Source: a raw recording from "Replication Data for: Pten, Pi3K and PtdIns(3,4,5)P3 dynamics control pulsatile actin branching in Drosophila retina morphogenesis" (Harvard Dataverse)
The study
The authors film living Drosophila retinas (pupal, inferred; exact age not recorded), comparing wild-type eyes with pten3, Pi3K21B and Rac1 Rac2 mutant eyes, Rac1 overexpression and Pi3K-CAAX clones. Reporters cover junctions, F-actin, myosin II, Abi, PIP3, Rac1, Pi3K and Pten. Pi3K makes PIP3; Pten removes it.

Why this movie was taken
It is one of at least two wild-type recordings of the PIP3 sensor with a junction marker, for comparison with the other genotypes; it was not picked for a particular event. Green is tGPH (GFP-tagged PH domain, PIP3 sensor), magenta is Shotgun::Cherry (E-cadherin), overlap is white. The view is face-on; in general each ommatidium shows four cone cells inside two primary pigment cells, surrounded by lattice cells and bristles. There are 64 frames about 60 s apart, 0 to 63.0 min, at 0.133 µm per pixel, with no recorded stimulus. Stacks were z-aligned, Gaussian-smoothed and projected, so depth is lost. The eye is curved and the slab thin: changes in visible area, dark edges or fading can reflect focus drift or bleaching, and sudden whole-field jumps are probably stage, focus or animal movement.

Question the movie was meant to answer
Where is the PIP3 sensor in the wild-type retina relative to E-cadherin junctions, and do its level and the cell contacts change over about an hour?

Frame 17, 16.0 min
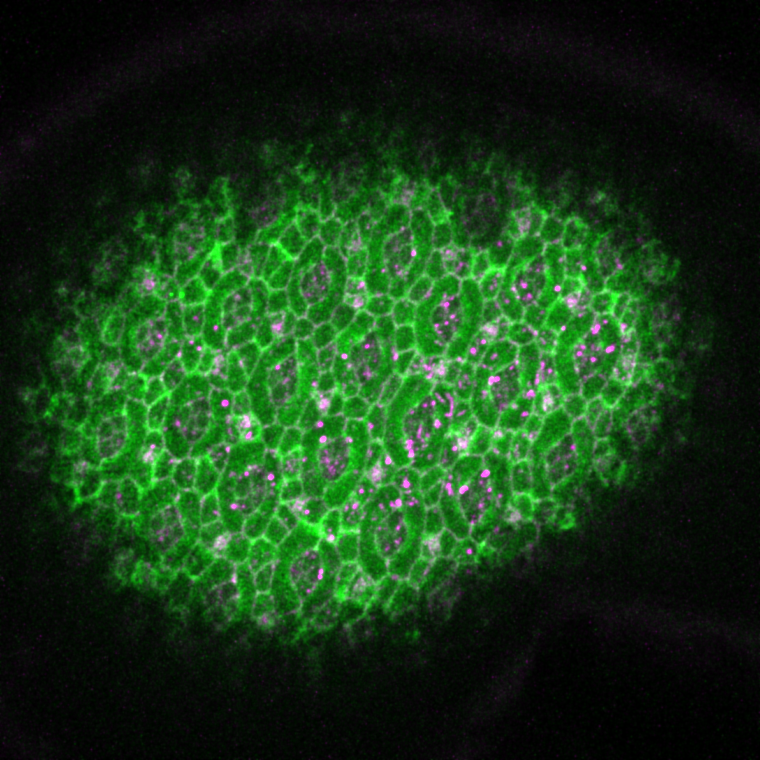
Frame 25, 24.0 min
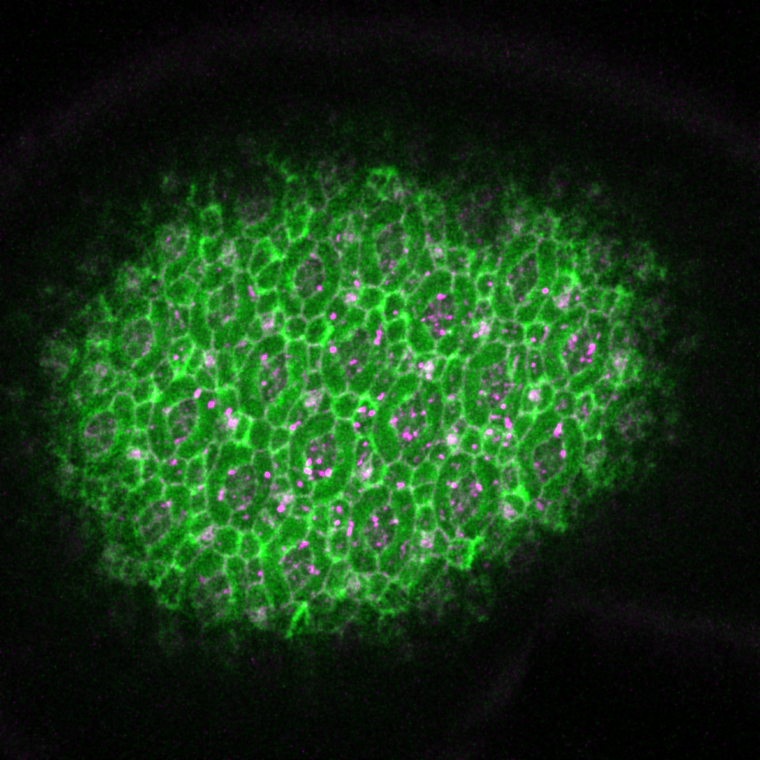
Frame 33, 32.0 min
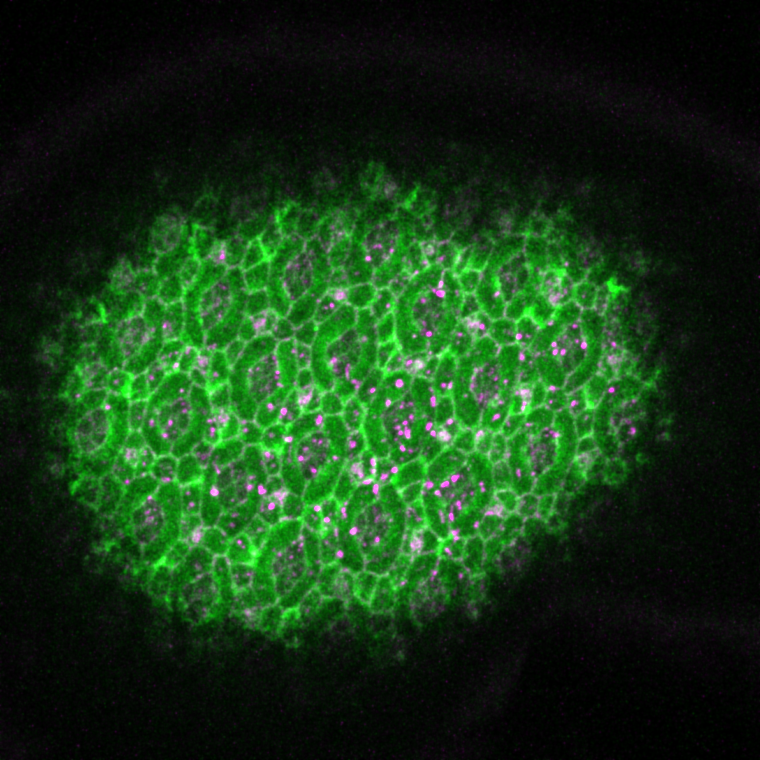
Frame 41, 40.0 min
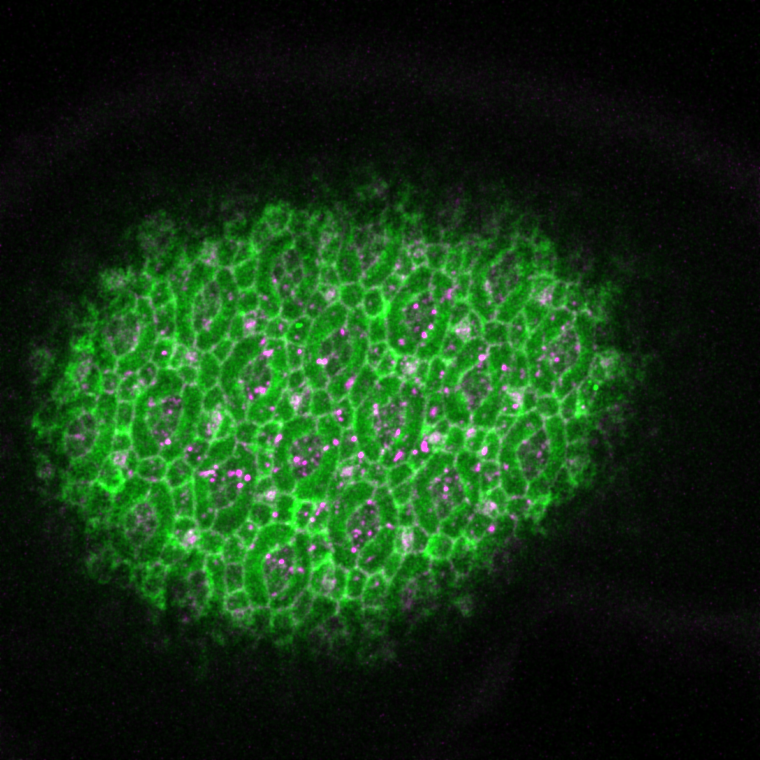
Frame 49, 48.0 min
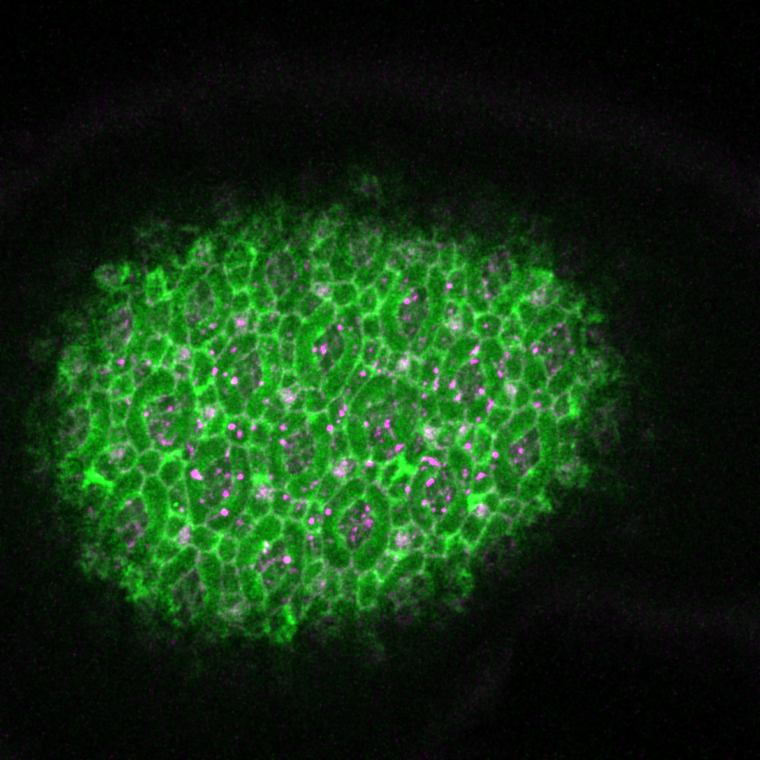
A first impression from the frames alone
A reversible neighbour exchange has a PIP3 burst at its vertex in both directions. In the frames, the upper lattice cell gains a contact with the primary cell at about 12-16 min. It holds this contact for about 25 min, then loses it by 47-48 min, when the pair returns to its starting arrangement. tGPH gathers at the vertex during the gain (12-13 min) and again during the loss (43-50 min). If PIP3 only drove edge growth by protrusion, a burst would be expected mainly on the gaining edge. A burst on both transitions suggests instead that PIP3 marks a vertex that has become able to change, or that it answers the strain of the change. A reversal also means the exchange was not locked in, so the lattice may test arrangements and reject them. Other epithelia are known to show reversible exchanges driven by fluctuations. The link to PIP3 here rests on one site, and membrane crowding at a short edge is an alternative.

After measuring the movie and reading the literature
Reversible cell-contact swap, but PIP3 pulses throughout
At one corner in a living fly retina, two neighbouring cells swap a contact and about half an hour later swap back, but a reporter of the lipid PIP3 brightens there about seven times in the hour and not only around the two swaps.

What could not be tested comes first: there is no neutral membrane marker, no z-stack and no usable mutant comparison of reversal rates. So nothing here shows what PIP3 does at the corner, or why the exchange reverses.

The exchange itself is seen, once, at one vertex. In E-cadherin, the upper lattice cell gains an edge with the primary cell at 11-13 min, holds up to 2.8 µm, and loses it at about 42 min; the perpendicular edge vanishes and regrows in mirror fashion. The reader dated the loss about five minutes late. Projection hides depth and the five-frame median blurs timing by two minutes; a plane shift could imitate part of this, but both complementary edges change and two segmentations agree.

The two bursts are a selection from seven. The corner brightens at frames 3, 14, 22, 28, 39, 50 and 62; 2 of 7 pulses lie within four frames of a crossing, no closer than shifted pulse trains give. The frame-22 burst matches the frame-14 one with the contact already formed, the signal is lowest at the second crossing, and the largest burst follows it by 4-10 min. Two crossings give little statistical power.

The reader's logic also fails: every T1 gains one edge while losing the other, so growth-linked bursts would be expected in both directions. By the edge table 5 of 7 pulses accompany or precede growth of one of the two edges; 2 of 7 do not. Lattice-lattice edges show a weak tGPH-growth correlation in both wild-type movies (r 0.10-0.12).

Several results go against this reading. Lattice-primary edges, the focal class, correlate only 0.03-0.07, and the focal correlation is negative. In pten3 the lag-0 correlation is zero and the profile looks like brightening at short edges, as crowding predicts. Around crossings tGPH is slightly raised in 3 of 3 measured movies, none significant alone, about p=0.03 combined. The event lists contain tracking errors. A small exchange-linked signal, from PIP3 or geometry, is therefore not excluded.

Reversible T1s are established in fly notum (PMC5703647) and reversions in retinal cone cells (PMC8180261). The source paper, whose title announces PIP3 dynamics and pulsatile actin branching, could not be read. What remains is one timed example in lattice cells, and an open question: do unusually pulsatile vertices exchange more often? No second convincing reversal was found in this movie or, by eye, in wild-type movie 6.

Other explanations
1) Membrane crowding or overlap at short edges: about 20% as main cause. Deciding test, a neutral membrane marker or the z-stack, is not available. For: pten3 profile above; in the main movie lattice-primary edges are slightly brighter when shorter (r about -0.10); red rises near frames 14-16 and 22-23. Against: focal brightness does not follow edge length (rho -0.01); frame-22 burst occurs at a 15-19 px edge; red does not rise in the largest burst.
2) PIP3 marks a vertex able to change, or answers strain (the reader's view): about 10%. Tests: burst timing came out against it here; Pi3K/Pten causality not testable. For: mean tGPH within 2 min of crossings is slightly positive in all 3 movies (+0.020, n=18, p=0.085; +0.026, n=17, p=0.14; +0.015, n=25, p=0.086); combined by hand (Fisher) p is about 0.03. The rise is small, the event lists contain tracking errors, and crowding predicts it too. Exchange sites are slightly brighter than persistent vertices (1.11 vs 1.06), and this site shows 3-4 peaks against a mean of 1.8.
3) Focus or projection mimicking the exchange: about 5%. Against: both complementary E-cadherin edges change and two segmentations agree.
4) PIP3 supports the new edge after exchange: main movie rise at 3-8 min, p=0.003, but p=0.76 with E-cadherin-only tracking, 0.40 in wild-type 6, 0.51 in pten3.

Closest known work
PMC5703647 (Curran 2017; passages opened), the nearest: fly notum T1s driven by junction-length fluctuations are reversible, often repeatedly within 75-180 min. Same: completed exchange that reverses in tens of minutes. Differs: notum, myosin II, no PIP3 in the passages read.
PMC8180261 (fly retina cone-cell intercalation; passages opened): reversions counted in wild type; failures to stabilise when Notch or endocytosis is impaired. Differs: cone cells over about 10 h, no PIP3.
PMC11001887 (abstract listing only): actomyosin pulses in follicle cells; loose analogy.
Lead from memory, not found and unread: Bardet et al. 2013, PTEN and junction lengthening during cell rearrangement; it may already cover the PIP3-T1 link.
Left as new: one timed example of a lattice/primary-cell exchange that reverses, with the PIP3 sensor recorded. No new mechanism.

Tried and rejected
Other automatic reversals in this movie: (427,411), (164,460), (558,394) looked like cone/primary or bristle misreads; (141,398), near the dim edge, is ambiguous. E-cadherin-only whole-field tracking gave 49 'T1s', including duplicates and errors; its crossing average (+0.011, p=0.086) is not relied on. Focal brightness vs rate of length change: rho about 0; vs edge length: rho -0.01; vs absolute rate at lag 3, r -0.45. Combined run on three mutant movies returned no output. Not run: neutral-marker normalisation, z-stack check, wild-type versus mutant reversal rates.

